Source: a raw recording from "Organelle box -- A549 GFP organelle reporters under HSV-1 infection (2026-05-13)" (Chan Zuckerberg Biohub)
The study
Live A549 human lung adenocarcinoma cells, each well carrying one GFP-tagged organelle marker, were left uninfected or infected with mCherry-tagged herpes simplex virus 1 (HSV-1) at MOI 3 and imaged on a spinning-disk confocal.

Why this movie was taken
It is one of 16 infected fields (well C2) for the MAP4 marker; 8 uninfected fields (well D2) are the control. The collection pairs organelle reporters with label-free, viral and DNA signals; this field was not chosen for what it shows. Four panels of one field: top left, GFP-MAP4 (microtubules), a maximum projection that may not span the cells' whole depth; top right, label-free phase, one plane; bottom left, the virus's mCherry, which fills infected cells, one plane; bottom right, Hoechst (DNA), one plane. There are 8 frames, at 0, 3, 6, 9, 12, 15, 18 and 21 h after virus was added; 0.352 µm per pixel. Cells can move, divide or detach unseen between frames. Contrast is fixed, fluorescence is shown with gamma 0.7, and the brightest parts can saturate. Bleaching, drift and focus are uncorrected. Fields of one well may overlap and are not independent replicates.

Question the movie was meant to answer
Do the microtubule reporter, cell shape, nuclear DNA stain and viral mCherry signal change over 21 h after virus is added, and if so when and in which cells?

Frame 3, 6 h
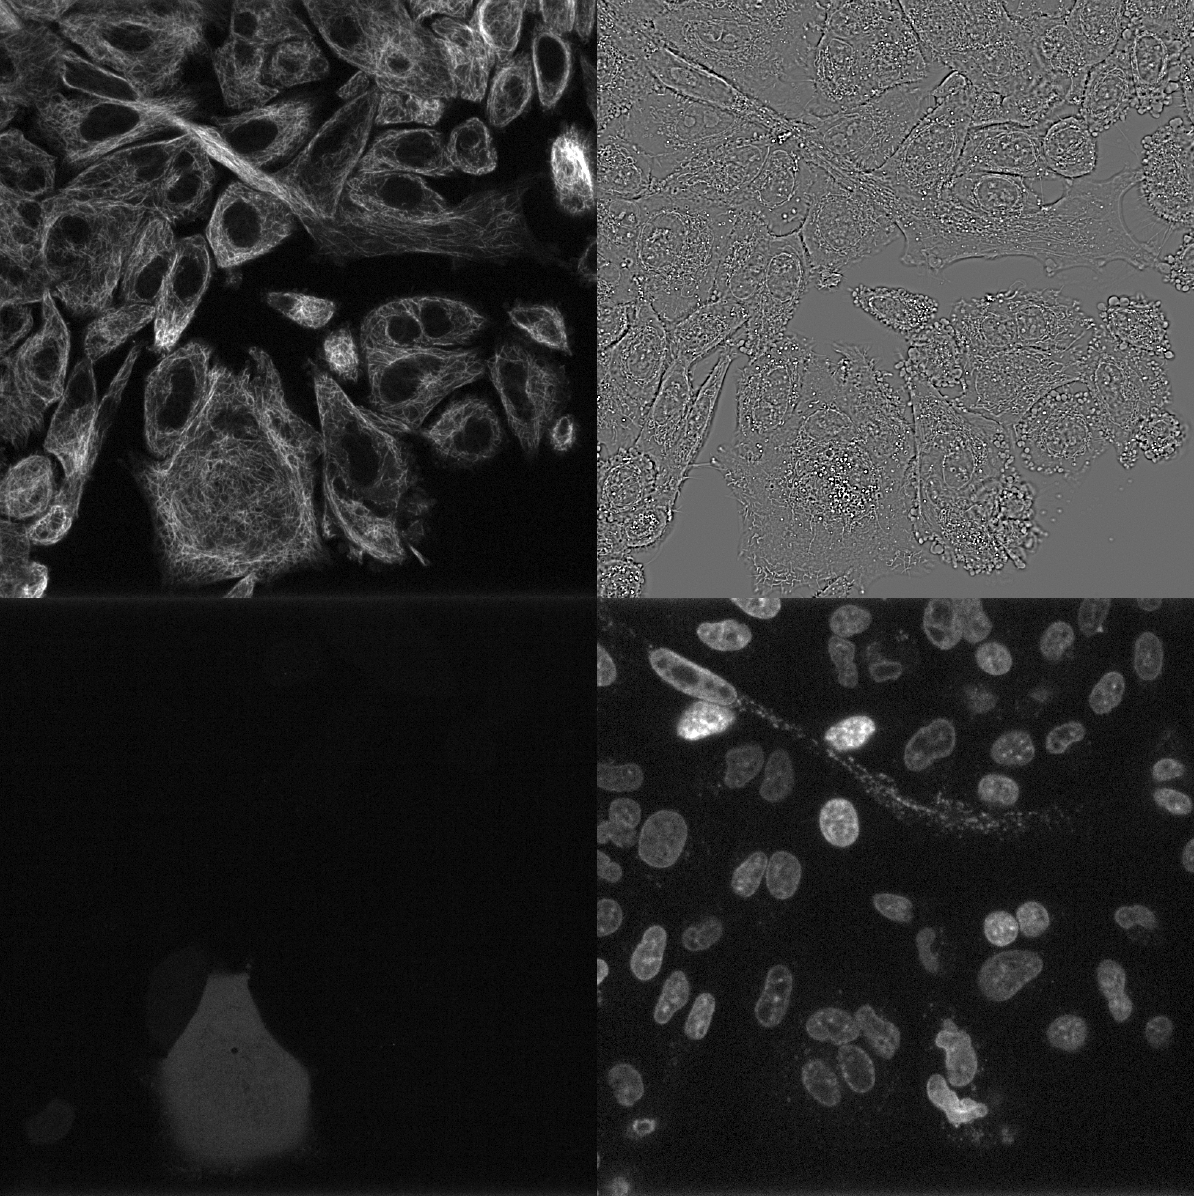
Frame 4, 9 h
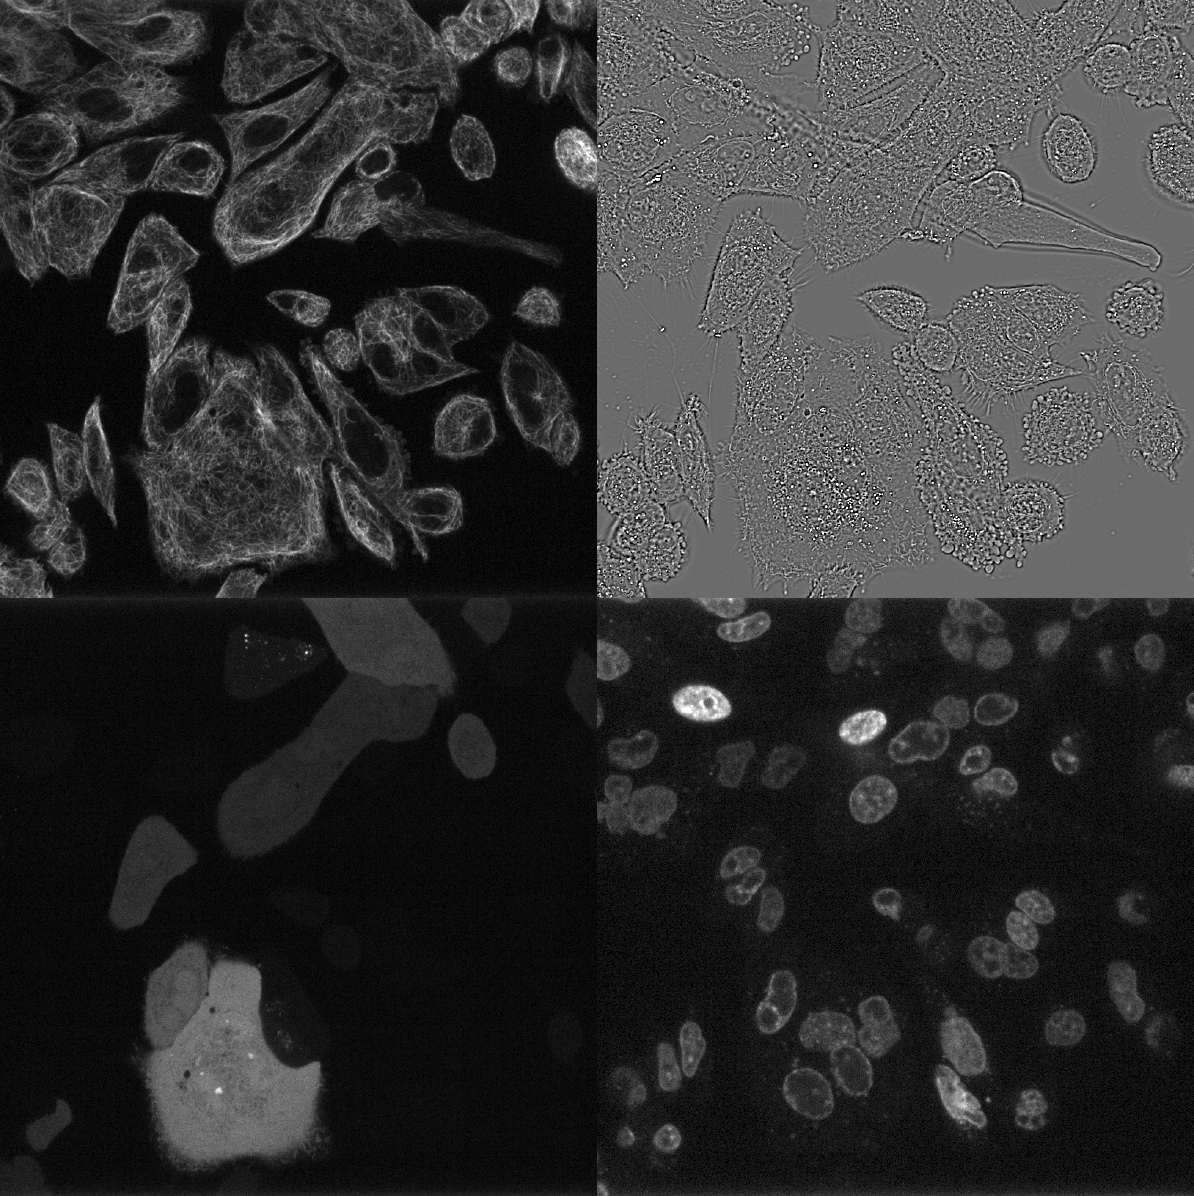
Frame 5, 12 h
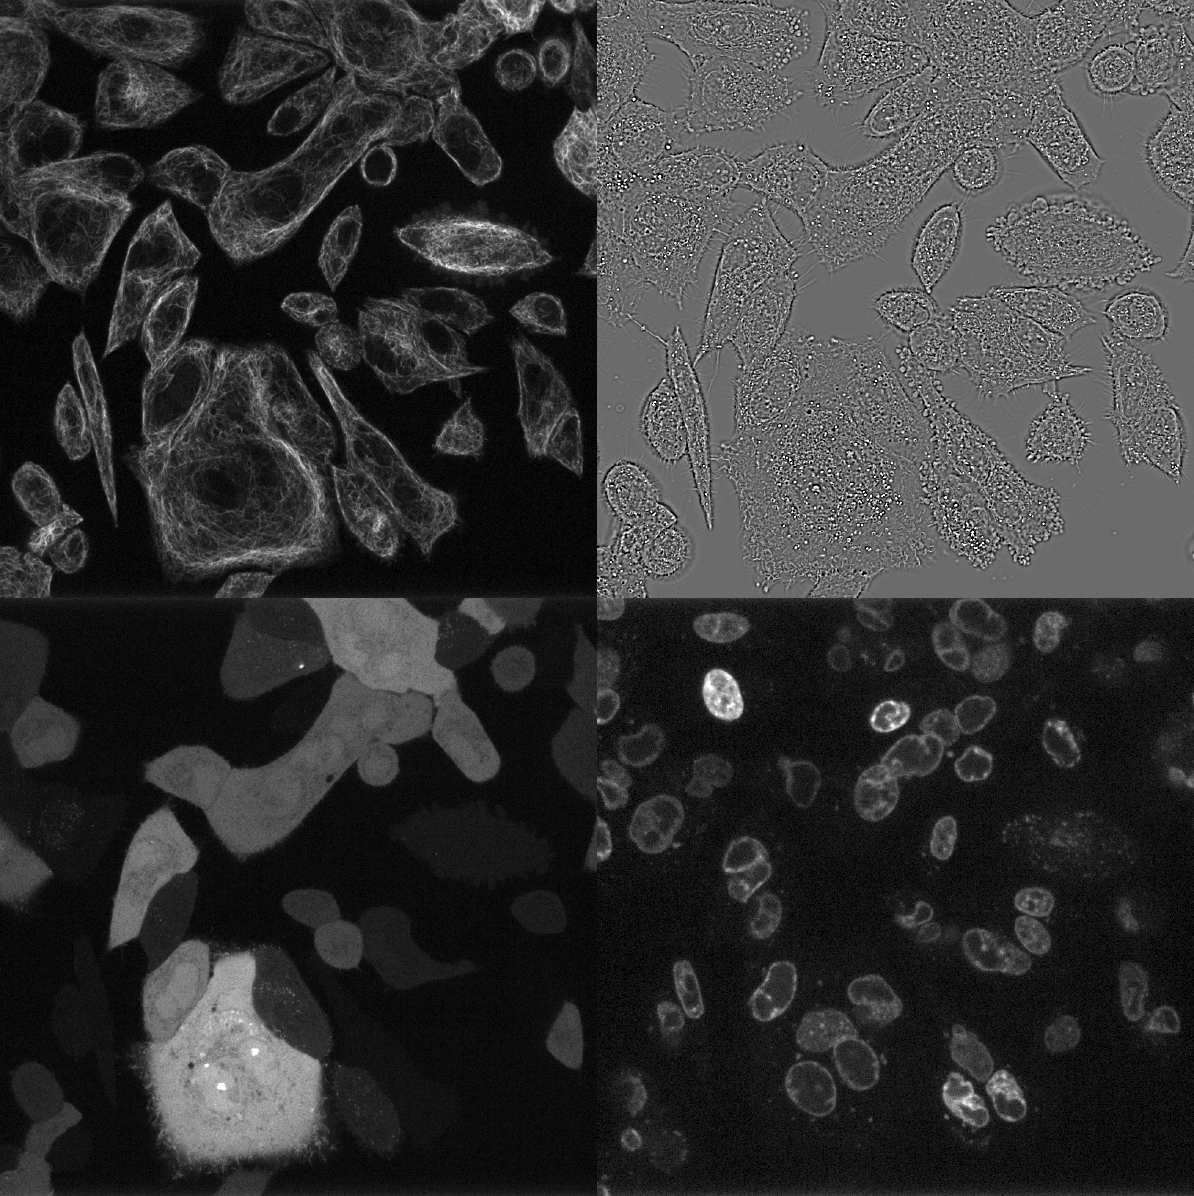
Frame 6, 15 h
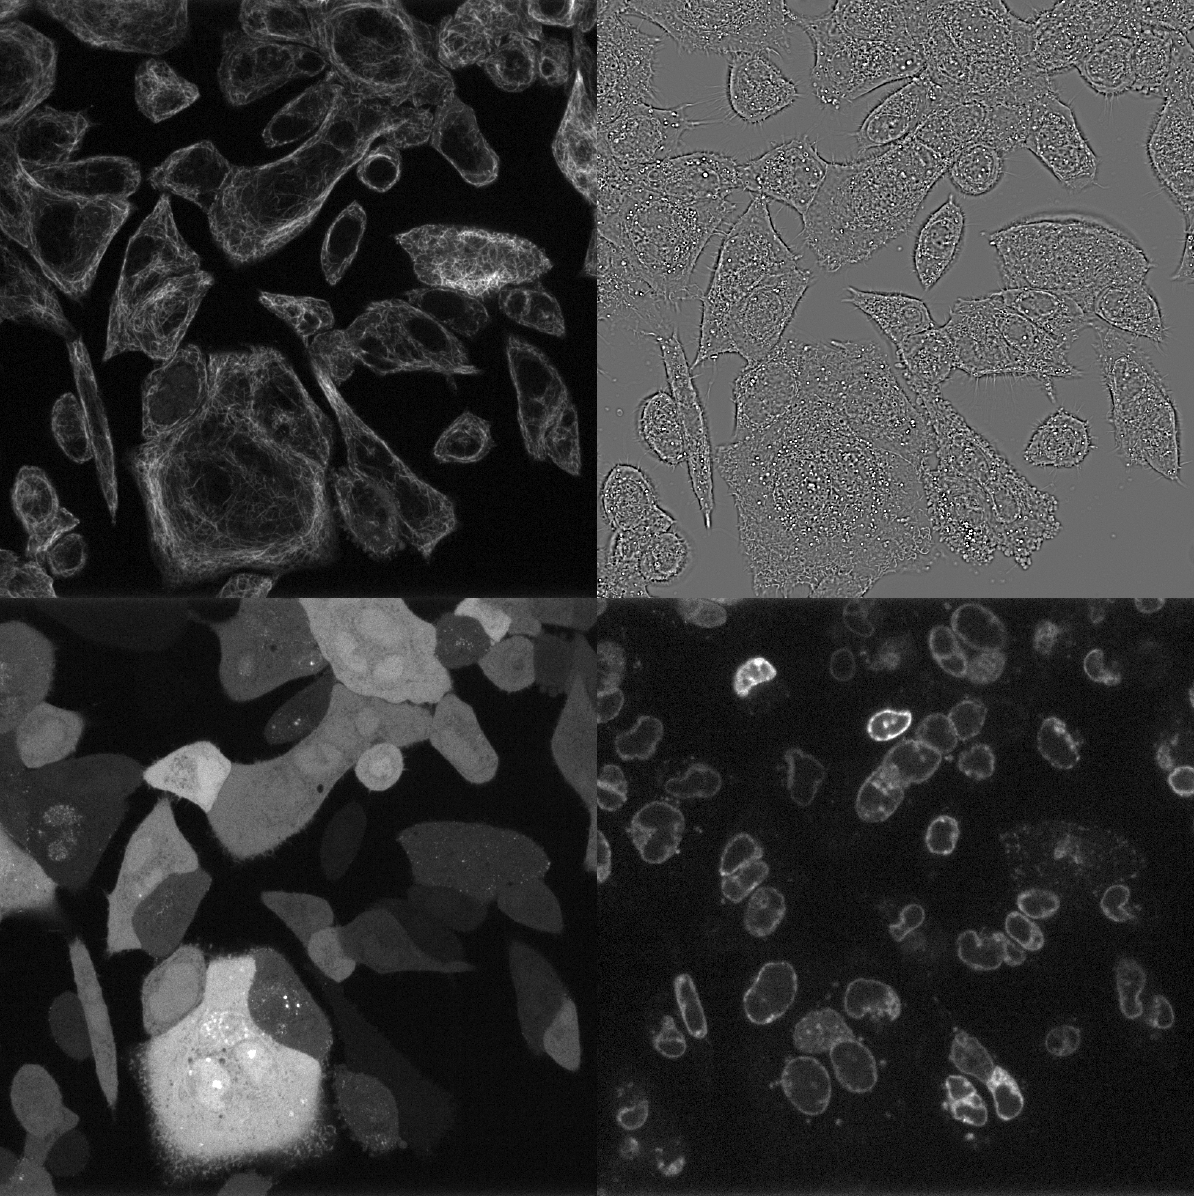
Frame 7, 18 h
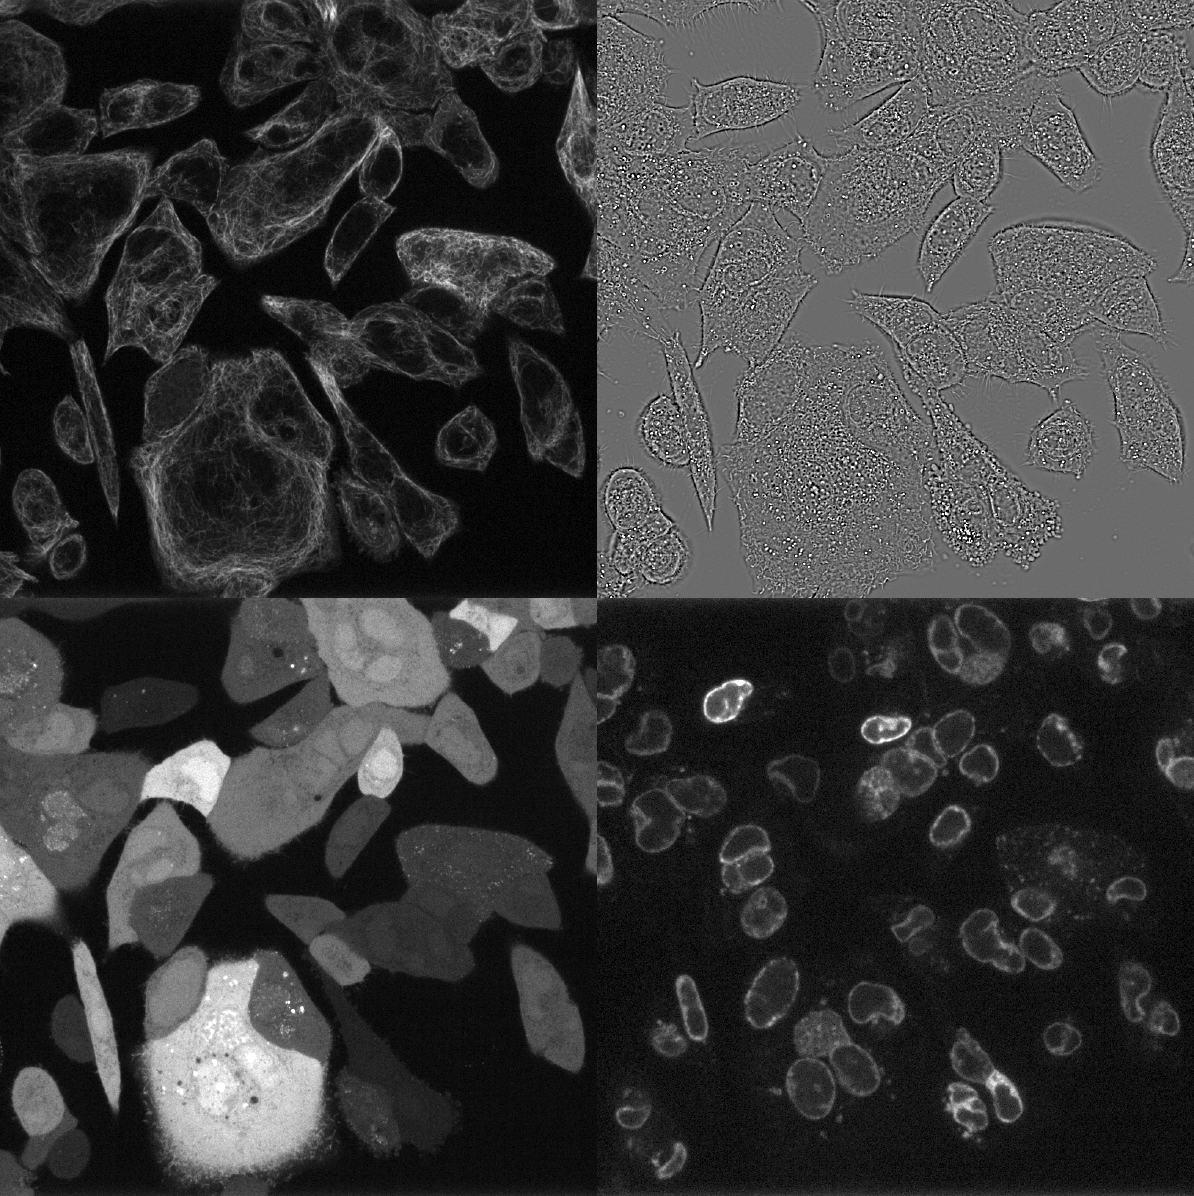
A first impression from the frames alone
A cell process may have pinched off as a nucleus-free fragment that keeps its microtubules and still gains viral mCherry. Seen: at 3-6 h Hoechst puncta follow the long process and its broad sheet, away from nuclei. At 9 h the dense bundle is gone, a tapered piece remains and phase shows a thin strand behind it. At 12 h a spindle-shaped body with dense MAP4 bundles and Hoechst puncta lies there, with no clear nucleus in the plane through later frames. It respreads by 15 h, its MAP4 stays among the brightest in the field, and its weak mCherry rises with puncta. Known: HSV-1 transcription needs a nucleus. Inference: if this is a severed cytoplast, its mCherry came from transcripts or protein inherited before separation, from a persisting bridge, or from a neighbour; lack of new viral gene expression could explain its preserved microtubules. A nucleus outside the single Hoechst plane is the main alternative.

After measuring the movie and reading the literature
Long cell may have retracted whole, not pinched
One long virus-infected cell that seemed to shed a nucleus-free piece more probably gathered its whole body in one place with its nucleus poorly in focus, but the single DNA plane and three-hour gaps cannot prove it.

The two tests that would decide this, a Hoechst stack through the body and frames between 9 and 12 h, cannot be run here. What follows concerns one event.

The long cell carries its nucleus at the far rear. At 0-6 h a dense MAP4 bundle and a trail of Hoechst puncta run from that nucleus into a broad front sheet. At 9 h the bundle is missing from the GFP projection and the nucleus from the Hoechst plane, while phase shows a thick, beaded, defocused strand over other cells. A rear that has lifted off would look like this; so might one about to break. At 12 h the strand is gone and a spindle body lies at the front.

Three measurements favour a whole cell. The body holds 2.0 to 6.6 times the MAP4 of the 9 h front, depending on whether a bright adjoining patch is part of it; in 28 of 28 isolated-body pairs of similar area the sum changed only 0.63-1.36 fold. A central Hoechst patch is present in 4 of 4 frames, with the mean of ordinary nuclei from 15 h, over a dip in MAP4. And mCherry, at baseline on the taper at 9 h, rises to 130, in pace with 2 of 4 nucleated neighbours, the other 2 ending at 235 and 309.

Against it: the body never shows a crisp nuclear ring or phase outline, though it is spread from 15 h; the patch is lobed and could be vesicles; 2-12 % of interior points have as deep a dip; the 9 h Hoechst haze is not unique; and in 0 of 31 tracked pairs did nuclear Hoechst halve. Two hand-picked cells do show a nucleus leaving the plane and returning, so it happens, but I have no rate.

Imaging could have made the finding. Hoechst and mCherry are single planes, the GFP projection may omit raised parts, and a compact shape brightens it. The 'missing' bundle at 9 h and the 'missing' nucleus afterwards are both what such cropping in depth gives.

None of 5 other movies shows a persistent nucleus-free body, but isolated bodies were few, with 2 cell-frames in the controls, so absence there is untested.

No paper comes with the record. The nearest work I opened is on rear retraction in matrix and ICP0-driven microtubule loss. Nothing here is established as new.

Judgement: whole-cell retraction about 68 %, severed fragment about 20 %, another cell 8 %, fusion 4 %. Cause and any role of the virus are untested. A nuclear void in the raw GFP stack would settle it.

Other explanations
1. Severed nucleus-free fragment: about 20 %. For: no crisp nucleus in 4 of 4 frames; 0 of 31 tracked pairs lost their nucleus from the plane; the rear could have detached with its nucleus; the patch is lobed and could be clustered dye-positive vesicles; a generous front at 9 h leaves only a 2-fold MAP4 gain. Against: the patch and dip, even the 2-fold gain exceeds 28 of 28 pairs, and mCherry rises from baseline after 9 h, which needs inherited transcripts, a bridge or transfer.
2. Another nucleated cell moved in between 9 and 12 h: about 8 %. For: the 3 h gap; a small cell with nucleus (399,183) touched the taper at 9 h. Against: the bright binucleate cell is still at the right edge at 12 h; the small cell is plausibly the spindle at (343,238) at 12 h, identity not proved; the puncta match the long cell.
3. Fusion with a nucleated neighbour: about 4 %. Against: the body stands apart at 12 h in phase with lower mCherry than 2 of 4 neighbours.
Preserved microtubules from lack of viral expression: not supported; the cell was MAP4-dense at 0-6 h and its mCherry rises; compact shape also raises a maximum projection.

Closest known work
Nearest to the preferred explanation, opened: PMC6863396 (passages), rear retraction driven by membrane tension and RhoA in cells in 3D matrix. Same: a cell rear pulled forward. Differs: no virus, no A549, no lifting over neighbours.
PMC2882321 (passages): ICP0 dismantles microtubules in HSV-1-infected Vero cells. Same: microtubules in HSV-1 infection. Differs: nucleated cells, no fragments.
PMC13419584 (passages; preprint): neutrophil cytoplasts lacking detectable nuclear signal. Same: nucleus-free state read from missing dye. Differs: cell type, in vivo, no virus.
PMC5392303 (passages): experimentally enucleated A549 cytoplasts still signal. Same cell line. Differs: irradiation, no virus, not spontaneous.
PMC12341899 (passages): enucleated amoebae migrate. Differs: organism, microsurgery.
PMC5676043 (not opened, abstract): single-cell variation in HSV-1 expression.
Left as new: nothing established. Only the untested fragment reading (viral reporter gain in a spontaneously severed A549 fragment) was not found in title/abstract searches.

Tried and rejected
Body as the bright binucleate cell: rejected. 6.6-fold MAP4 gain as a firm number: narrowed to 2.0-6.6 after measuring the adjacent patch. Hoechst haze as proof of a travelling nucleus: weak, higher grid values lie near dim nuclei the mask missed. MAP4 dip as proof: weak, 2-12 % of points are as low. Focus loss as common: not upheld, 0 of 31 pairs. My earlier statement that the screen passed the main body because its patch counted as a nucleus: wrong; its mask was merged with neighbours. C_2_0 piece as a second fragment: rejected.

